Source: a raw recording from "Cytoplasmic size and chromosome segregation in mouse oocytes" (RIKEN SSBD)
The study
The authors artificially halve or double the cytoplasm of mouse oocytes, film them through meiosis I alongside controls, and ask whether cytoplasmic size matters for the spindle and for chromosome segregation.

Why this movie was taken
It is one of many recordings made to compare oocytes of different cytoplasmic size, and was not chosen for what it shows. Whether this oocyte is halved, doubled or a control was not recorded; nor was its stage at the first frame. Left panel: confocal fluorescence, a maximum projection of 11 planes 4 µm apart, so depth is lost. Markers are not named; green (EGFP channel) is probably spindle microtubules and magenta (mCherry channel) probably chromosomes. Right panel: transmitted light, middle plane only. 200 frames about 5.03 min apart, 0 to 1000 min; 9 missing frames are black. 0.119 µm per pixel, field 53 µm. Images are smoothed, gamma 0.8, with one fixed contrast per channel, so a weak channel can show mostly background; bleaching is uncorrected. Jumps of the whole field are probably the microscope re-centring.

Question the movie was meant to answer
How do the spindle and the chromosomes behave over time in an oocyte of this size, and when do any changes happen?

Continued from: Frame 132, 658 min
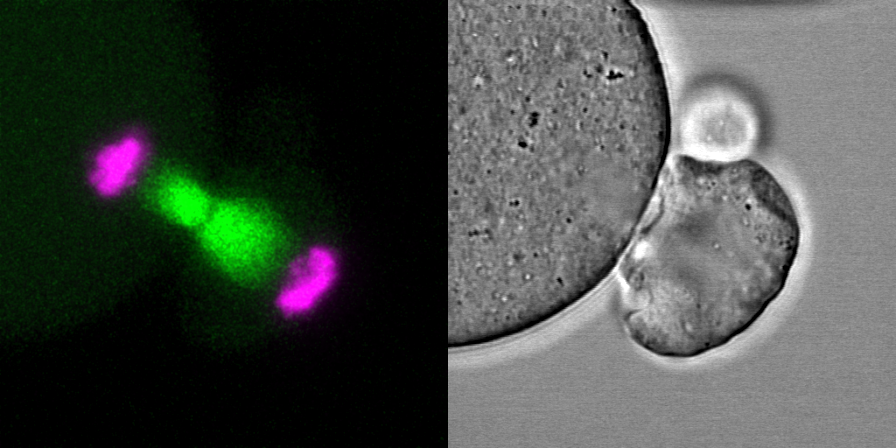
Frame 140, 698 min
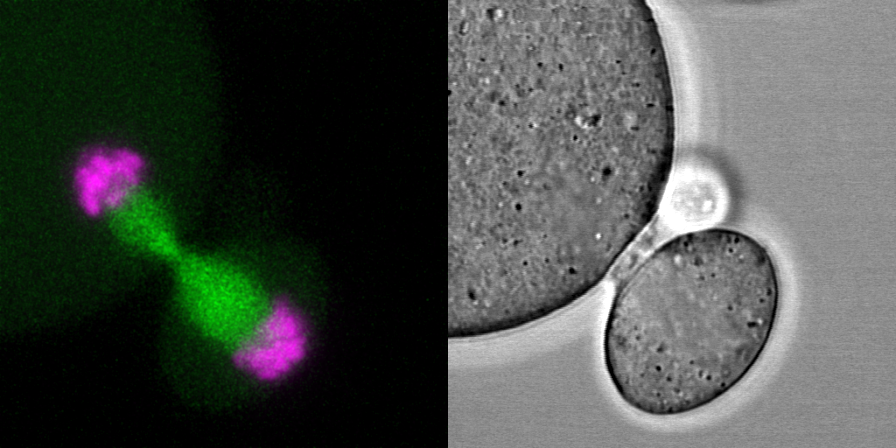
The oocyte is in late telophase I: sliding has largely stopped, while its central spindle keeps narrowing and the chromosomes reorganize without obviously decondensing. The homologue sets stay about 26–28 µm apart in projection, but the midzone's waist thins from roughly 4 to 2 µm. Its dim central line persists, with microtubule signal about a fifth below either side until 693 min and a third below by 698 min. Ring constriction has probably compacted the bundle into a midbody. Microtubules still cross it, so abscission is not shown.

From 678 min the chromosome sets lose their flat, compact shape and become thicker, uneven cups opening toward the midzone. Microtubules now reach or overlap them, closing the earlier gaps, so any half-spindle disassembly was not lasting. In mouse oocytes CDK1 rises again without an interphase; renewed nucleation around the chromosomes could be starting a meiosis II spindle, though midzone spreading or tilt could explain this overlap.

The polar body's lobes smooth by 678–683 min and it rounds into an oval about 22 by 18 µm, probably as cortical contraction relaxes.

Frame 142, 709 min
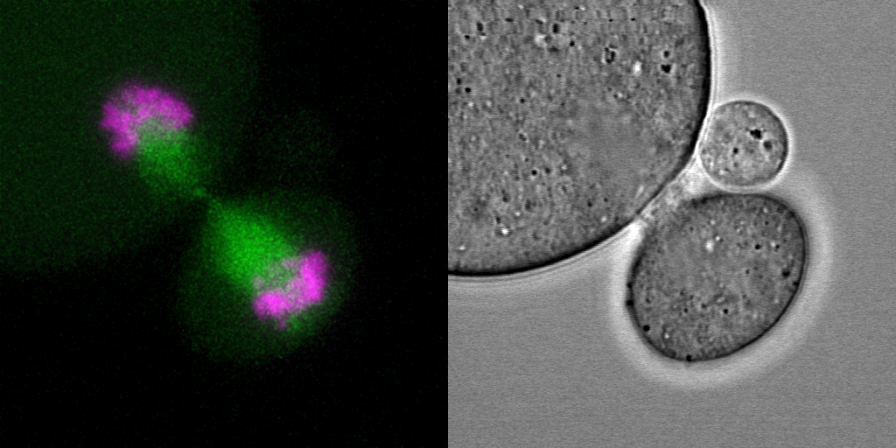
The oocyte is leaving telophase I: its central spindle is coming apart at the waist while each half gathers around its own chromosomes. The microtubule bridge thins from about 2 µm to a faint thread of 1 µm or less by 709 min, and the half inside the oocyte dims and becomes more diffuse. Midzone bundles are probably depolymerizing as crosslinkers are lost. A dim thread still seems to cross the boundary, so abscission is not shown.

The homologue sets stay about 26–27 µm apart in projection, confirming that sliding has ended. Both open into deeper cups, the oocyte's set widening from roughly 8 to 10–11 µm, and microtubules extend farther into their hollows. This supports early meiosis II spindle assembly, probably with CDK1 rising again, over simple midzone spreading, though tilt could widen the cups and neither half is bipolar yet. The polar body's set changes similarly, so it probably received active cytoplasm too.

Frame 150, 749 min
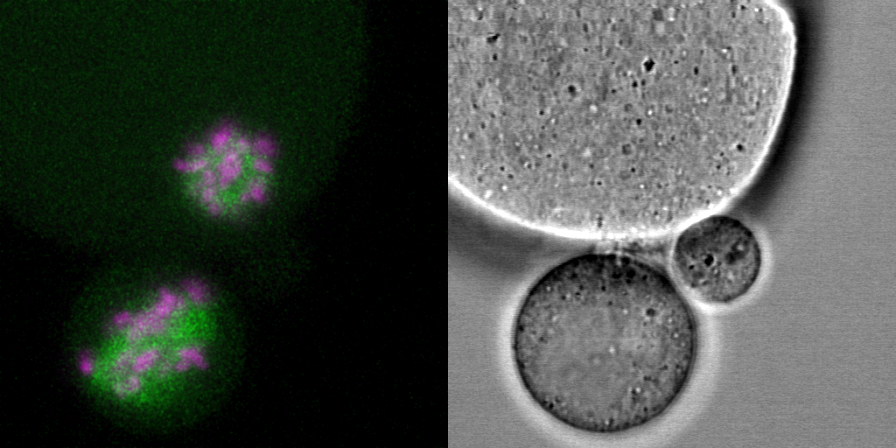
The oocyte has entered meiosis II without an interphase: its chromosomes stay condensed and a new spindle forms around them. The last midzone thread disappears by 714 min, so the two microtubule systems separate, although a thin membrane bridge could persist.

Inside the oocyte, microtubules initially fill only the midzone side of the chromosome cup. By 724 min they cap both sides, forming a mass about 18 µm long with the chromosomes in between, which supports early bipolar assembly, probably driven by chromatin-based nucleation and CDK1 reactivation. The chromosomes then spread into separate bodies, probably sister-chromatid pairs in prometaphase II. By 744–749 min they project as a patch about 12 µm wide without two clear caps. The oocyte shifts and refocuses at the same time, so an end-on view is more likely than spindle collapse.

The polar body rounds to about 21 µm, and its chromosomes disperse over microtubules to span about 17 µm. That strengthens the idea that it received active cytoplasm, but its bipolarity is unproven.

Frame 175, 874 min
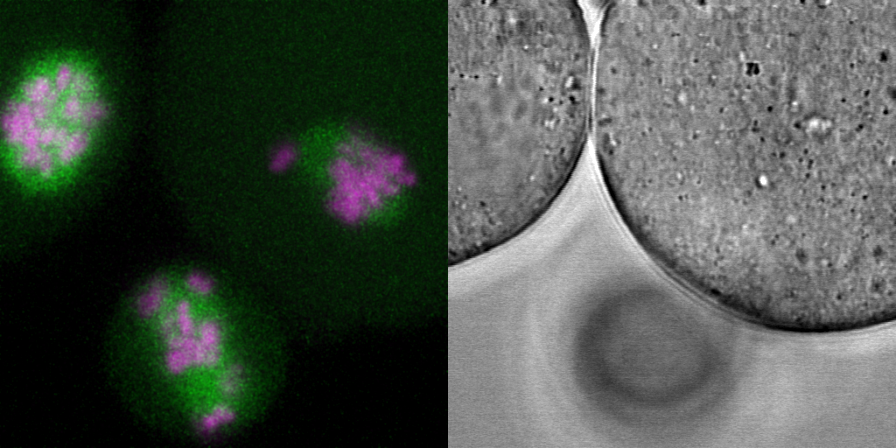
The oocyte is in prometaphase II, and most of its chromosomes are gathering, though no clean plate forms. Through 789 min its chromosomes stay as separate bodies scattered over a microtubule mass about 14 µm across. By 814 min the mass looks elongated, which supports the earlier end-on reading over spindle collapse. Most chromosomes already lean to one side at 809–814 min, and between 834 and 874 min they draw into a cluster about 10 µm wide, probably as kinetochores gain stable attachments. One body remains about 10 µm away, at the spindle's far end. Microtubules show mainly on that side, so the cluster is lopsided, or tilt hides the other half-spindle.

The polar body builds an active spindle too: at 834 min its microtubules flank a loose central group of chromosomes, but at least one body already sits at a spindle end. No plate forms, and by 874 min several bodies lie at both ends, about 18 µm apart.

The oocyte's spindle now projects farther from the cortex, but the polar body also leaves focus, so the cell probably rolled. The bright spindle entering alongside belongs to the neighbouring oocyte.

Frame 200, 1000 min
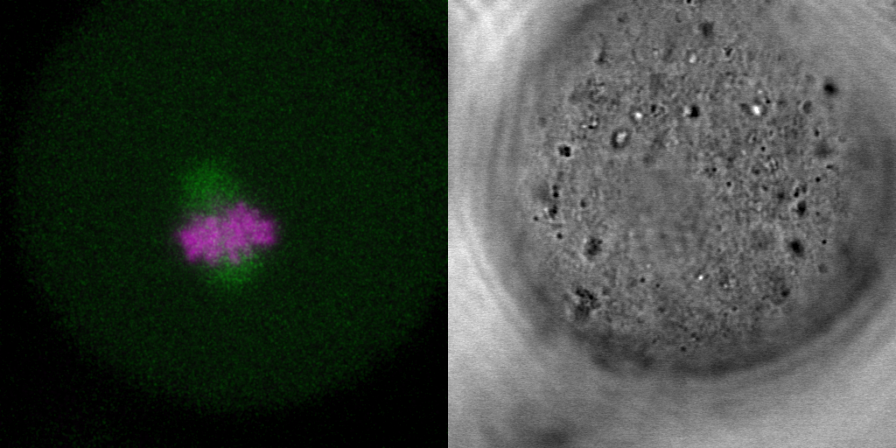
The oocyte brings its chromosomes into a metaphase II plate, about 15.5 hours after nuclear breakdown. The stray body is last seen at the spindle's end at 884 min and is gone from there by about 890 min. By 925–930 min all visible chromosomes form one compact group about 11 µm wide, with microtubules on both sides, and from 950 min this reads as a band across a bipolar spindle. At 980 min, seen most nearly side-on, the band is about 6 µm thick and the spindle roughly 16–17 µm long, shorter in projection than the 20–22 µm of meiosis I. Brief broadening at 955–965 min is probably tilt. The plate persists to 1000 min without anaphase, consistent with EMI2 restraining APC/C, although 50 minutes cannot prove arrest.

The polar body's chromosomes stay scattered along its spindle, some at both ends 19–20 µm apart at 960 min, then leave view. Its small cytoplasm may activate assembly without sustaining alignment.

The oocyte appears to have rolled: its spindle projects near the centre, but the transmitted plane is an off-equator slice holding a granule-poor patch there, so it may still be cortical in depth. The projected outline, about 53 µm across, still favours a halved oocyte.

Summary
Meiosis I pairs homologues on an acentrosomal spindle, holds them until the checkpoint permits cohesin cleavage, then discards one set with little cytoplasm. This oocyte began with an intact germinal vesicle and broke it down at about 15–20 min. Its chromosomes clumped, and the growing microtubule mass carried the bivalents out over its surface by 111 min. They left the spindle ends between 146 and 176 min and formed a nearly finished plate by 216–281 min, with up to 19 bodies resolved face-on. The plate then held for over five hours while rocking. Anaphase began between 618 and 623 min from a spindle lying almost parallel to the cortex; within about 20 min the spindle turned to point outward and pushed one set into the forming polar body. Midzone sliding probably extended the separation to 26 µm while the bridge narrowed. The bridge's last microtubules vanished by 714 min. Without decondensing, the chromosomes gathered on a new spindle, forming a metaphase II plate by about 950 min that held to 1000 min.

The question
The movie answers the timing clearly for this oocyte, but the effect of size only partly. Breakdown (15–20 min), alignment (146–281 min), anaphase (618–623 min, about 10 hours after breakdown) and polar body formation (623–714 min) are well bracketed. The metaphase I spindle stays about 20–22 µm long in projection (613 min), and segregation leaves no lasting laggard (638–658 min), though equal partition was not counted. A diameter of about 54 µm favours a halved oocyte, but treatment was not recorded. Two companion recordings fit a size trend: an oocyte of roughly 75–80 µm had a metaphase I spindle about 10% longer and took about 8 hours from breakdown to anaphase, and a larger one holding two germinal vesicles had one about 40% longer and took about 7 hours. With one oocyte of each kind, a doubled chromosome set in the last, and different recording days, neither difference can be attributed to size. Rolling and lost depth leave spindle migration before anaphase uncertain.

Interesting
1. The polar body builds its own spindle (749–960 min), but its chromosomes stay scattered while the oocyte's align. Its small cytoplasm may lack alignment factors, or its homologue set may be damaged. The contrast is fairly certain until it leaves view; the cause is not. Kinetochore and checkpoint imaging, or polar bodies enlarged by compression, could test this.

2. The polar body measures about 22 by 18 µm, perhaps 5–6% of the oocyte's volume. Its size may follow the spindle and cortical domain rather than cell volume, so a small oocyte would lose proportionally more. The 75–80 µm companion extruded one of similar length, but it later swelled and burst, so confidence stays low; three-dimensional volumes across halved, control and doubled oocytes would test it.

3. Anaphase starts with the spindle about 80° from the cell's radius (618 min), and it is nearly radial by 638 min, with two protrusions of which only one receives chromosomes (623–628 min). The turn relative to the cell is fairly certain; its cause is not visible. In other mouse oocytes, F-actin drives a further outward spindle migration once CDK1 falls, and spindles not perpendicular to the cortex furrow earlier (PMC6168559). A small cell may leave too little distance to orient the spindle beforehand. F-actin imaging, with orientation at anaphase scored across cell sizes, could test this.

